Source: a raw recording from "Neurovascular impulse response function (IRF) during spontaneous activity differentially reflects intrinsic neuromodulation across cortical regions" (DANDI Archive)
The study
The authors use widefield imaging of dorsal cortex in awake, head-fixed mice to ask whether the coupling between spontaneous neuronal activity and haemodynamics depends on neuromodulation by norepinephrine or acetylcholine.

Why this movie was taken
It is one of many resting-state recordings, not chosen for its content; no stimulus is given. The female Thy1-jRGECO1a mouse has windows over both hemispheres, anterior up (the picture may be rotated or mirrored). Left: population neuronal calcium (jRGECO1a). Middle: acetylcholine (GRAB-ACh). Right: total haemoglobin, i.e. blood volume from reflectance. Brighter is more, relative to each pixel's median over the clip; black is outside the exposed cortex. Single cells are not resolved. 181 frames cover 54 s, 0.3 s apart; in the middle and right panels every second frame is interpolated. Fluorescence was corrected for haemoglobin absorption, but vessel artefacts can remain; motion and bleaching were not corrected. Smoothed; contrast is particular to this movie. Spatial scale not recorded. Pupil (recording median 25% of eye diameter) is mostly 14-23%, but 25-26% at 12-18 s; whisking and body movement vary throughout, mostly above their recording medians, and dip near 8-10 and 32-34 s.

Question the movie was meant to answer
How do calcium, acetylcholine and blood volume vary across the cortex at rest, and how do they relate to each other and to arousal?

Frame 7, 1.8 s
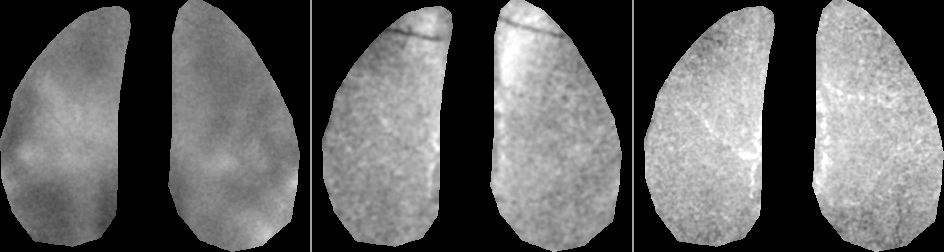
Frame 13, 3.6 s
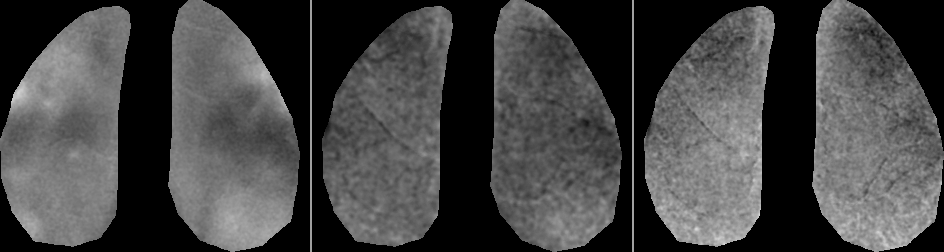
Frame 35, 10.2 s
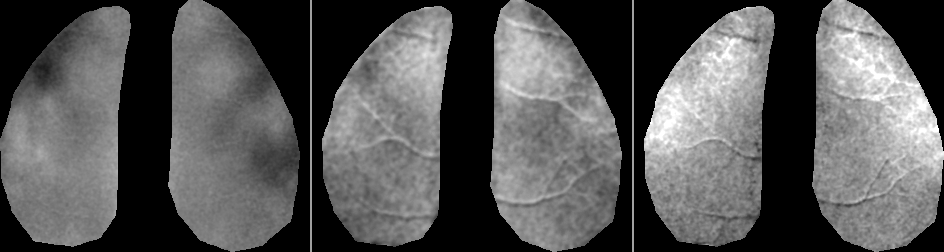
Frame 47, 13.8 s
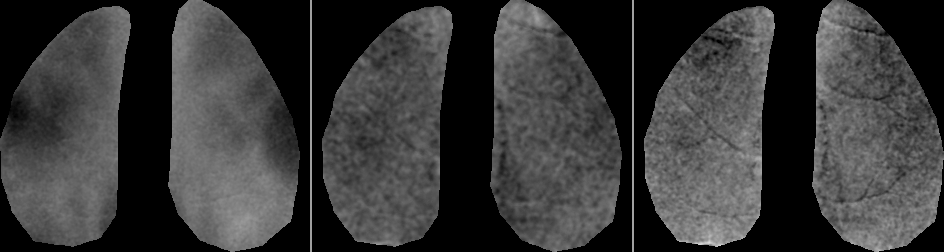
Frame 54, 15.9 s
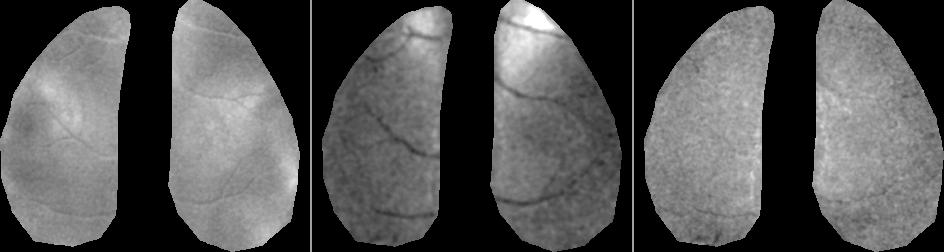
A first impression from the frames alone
A tiny right lateral neuronal island keeps reactivating at the same place, often while the adjacent margin is low. In the close-ups a compact calcium focus returns to almost the same spot at about 1.5, 4.5, 15.3, 18.3, 26.1, 29.4, 34.2, 36.6, 43.2 and 51.3 s, and very near it at 52.8 s. In most of these frames the cortex lateral to it is low and mid-cortex is moderately active. No equally consistent left partner is evident. The notes describe margin and mid-cortical firing but not this island. Inference: it may be a separate body representation or association node that belongs with the limb/mid-cortical network rather than the neighbouring margin. A local patch of high expression or an optical feature could also give a fixed spot.

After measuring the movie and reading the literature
Small right-cortex spot repeatedly lights up
In one 54-second clip of a resting mouse, a small fixed patch of the right side of the cortex brightened briefly 17 times, most likely as one of many small patches of the body or whisker map, but it did not do so comparably in the same mouse's other clip.

The focus is there, in one clip. Seventeen contrast peaks above 0.9% dF/F occur within a few pixels of y148, x257 in 181 frames; ten match the reader's eleven frames and seven were missed. It is an oblique ellipse of 18 x 10 px, on for about one sampled frame, without rhythm, equally in both halves. It is off the vessels. A ring of neighbouring cortex explains 95% of its variance, yet what remains is larger than at 392 of 392 control sites. Smoothing was the same at all control sites, so it alone does not explain the spot.

What speaks against a special role should come first. In the same mouse's other run, aligned by vessels, there are no peaks above 0.9% against 19 frames here, and the seed map does not repeat: r -0.31, where random sites have a median of 0.40. Only weak local structure remains (sector residual at the 94th percentile). The spot's links with anterior lateral, visual and posterolateral sites (0.47 to 0.58 here) are absent there. I first took it to be movement-linked, since contrast followed body movement and whisking (rho 0.57 and 0.53). That does not hold: the sector residual gives 0.12 and 0.20, the other run gives no relation, and only 9 of 17 events fall in bins with above-median movement. Pupil correlates (rho 0.67) but was one of several tests in 27 bins. The cause of the events is untested.

Nor is the spot alone. At least six other foci recur about as often, some in left/right pairs. The low margin is present in 11 of 11 claimed frames, but the relation vanishes against medial neighbours only (r 0.03), so a dark margin may mainly make the spot visible. No equal left partner was found: 0.25 against 0.35-0.76 for five pairs. Mid-cortex is not its preferred partner (0.13 in the sector residual).

My best reading, inferred at about 60%, is a small unit of the right somatosensory map. No atlas or sensory map could test which. A hot spot is disfavoured by a ring gain of 0.99 in the other run (1.14 here), but baseline fluorescence and motion were not checked.

The record does not mention it; I did not find the source paper. The nearest opened paper, PMC5328594, already maps spontaneous activity onto parts of somatosensory cortex. What is left is one more site, in 1 of 2 clips of one mouse: genuine, but of low interest.

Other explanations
1. Optical or expression hot spot (about 15%). For: fixed place, gain over ring 1.14, no left partner. Against: ring gain 0.99 in the other run; 0 events above 0.9 there; contrast is negative at the large global peaks in frames 25, 32, 33. Frame 69 is clipped and gives no test. Baseline brightness not available.

2. Vessel, motion or haemoglobin-correction artefact (about 10%). Against: not on a vessel; local HbT correlation peaks at 0.28 about 0.6 s later, inside the random range (-0.10 to 0.30). Unresolved: local GRAB-ACh rises with it at lag 0 (0.53; random 95th percentile 0.42), which may be acetylcholine, crosstalk or shared residual. Motion was not corrected or tested here.

3. Separate association node in a limb/mid-cortical network (about 5%). For: r 0.40 with right mid-cortex, 0.58 with the FL-labelled site. Against: visual and posterolateral sites correlate equally; mid-cortex falls to 0.28 after global removal and 0.13 in the sector residual; the other run gives -0.24.

4. Active opposition with the margin: r -0.43 for; 0.03 with medial-only contrast against. Not excluded, not supported.

5. Noise or frame choice (under 5%): 99.8th percentile recurrence, 10/10 across halves.

The remainder, about 5%, is unassigned.

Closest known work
NEAREST: PMC5328594 (opened, passages): spontaneous motifs and seed maps in named S1 parts, including barrel, limb, trunk and 'unassigned' cortex. Same: spontaneous activity confined to map areas. Differs: averages over spikes or seeds, homotopic in both hemispheres. Left as new: only one further site, one-sided by the test used, in one clip.

PMC7026117 (opened, passages): spontaneous depolarization motifs in limb and barrel cortex, voltage dye; larger regions, stress question.

PMC7179949 (opened, passages): LocaNMF, localized components within regions, consistent across sessions; task data.

PMC11177117 (opened, passages): same kind of preparation; ROI averages.

PMC11136495, PMC10097678: search results only, not opened; leads.

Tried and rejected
Movement drive: correlations in checks were not borne out by the sector residual, the other run or the event count. Scaled copy of the surround: rejected by sector regression, although the ring explains 95%. Vessel coincidence: a check was 10 px out of register; redone in a check. Repeat in the other run: far-field map -0.27 in a check and -0.31 with corrected registration; near-field match 0.81, 88th percentile, and sector residual 0.36, 94th percentile, suggest at most a weak domain there. Margin suppression: gone with medial-only contrast. Rhythm: none. Left partner: weak. Fixed gain: not carried over.

PROCESSING. Smoothing and the Gaussian difference can make compact blobs, but control sites got the same treatment. Median subtraction removes baseline, so expression cannot be checked. Keeping every third frame limits timing. Fifty-four of 600 s were seen, which may over- or under-represent the spot.

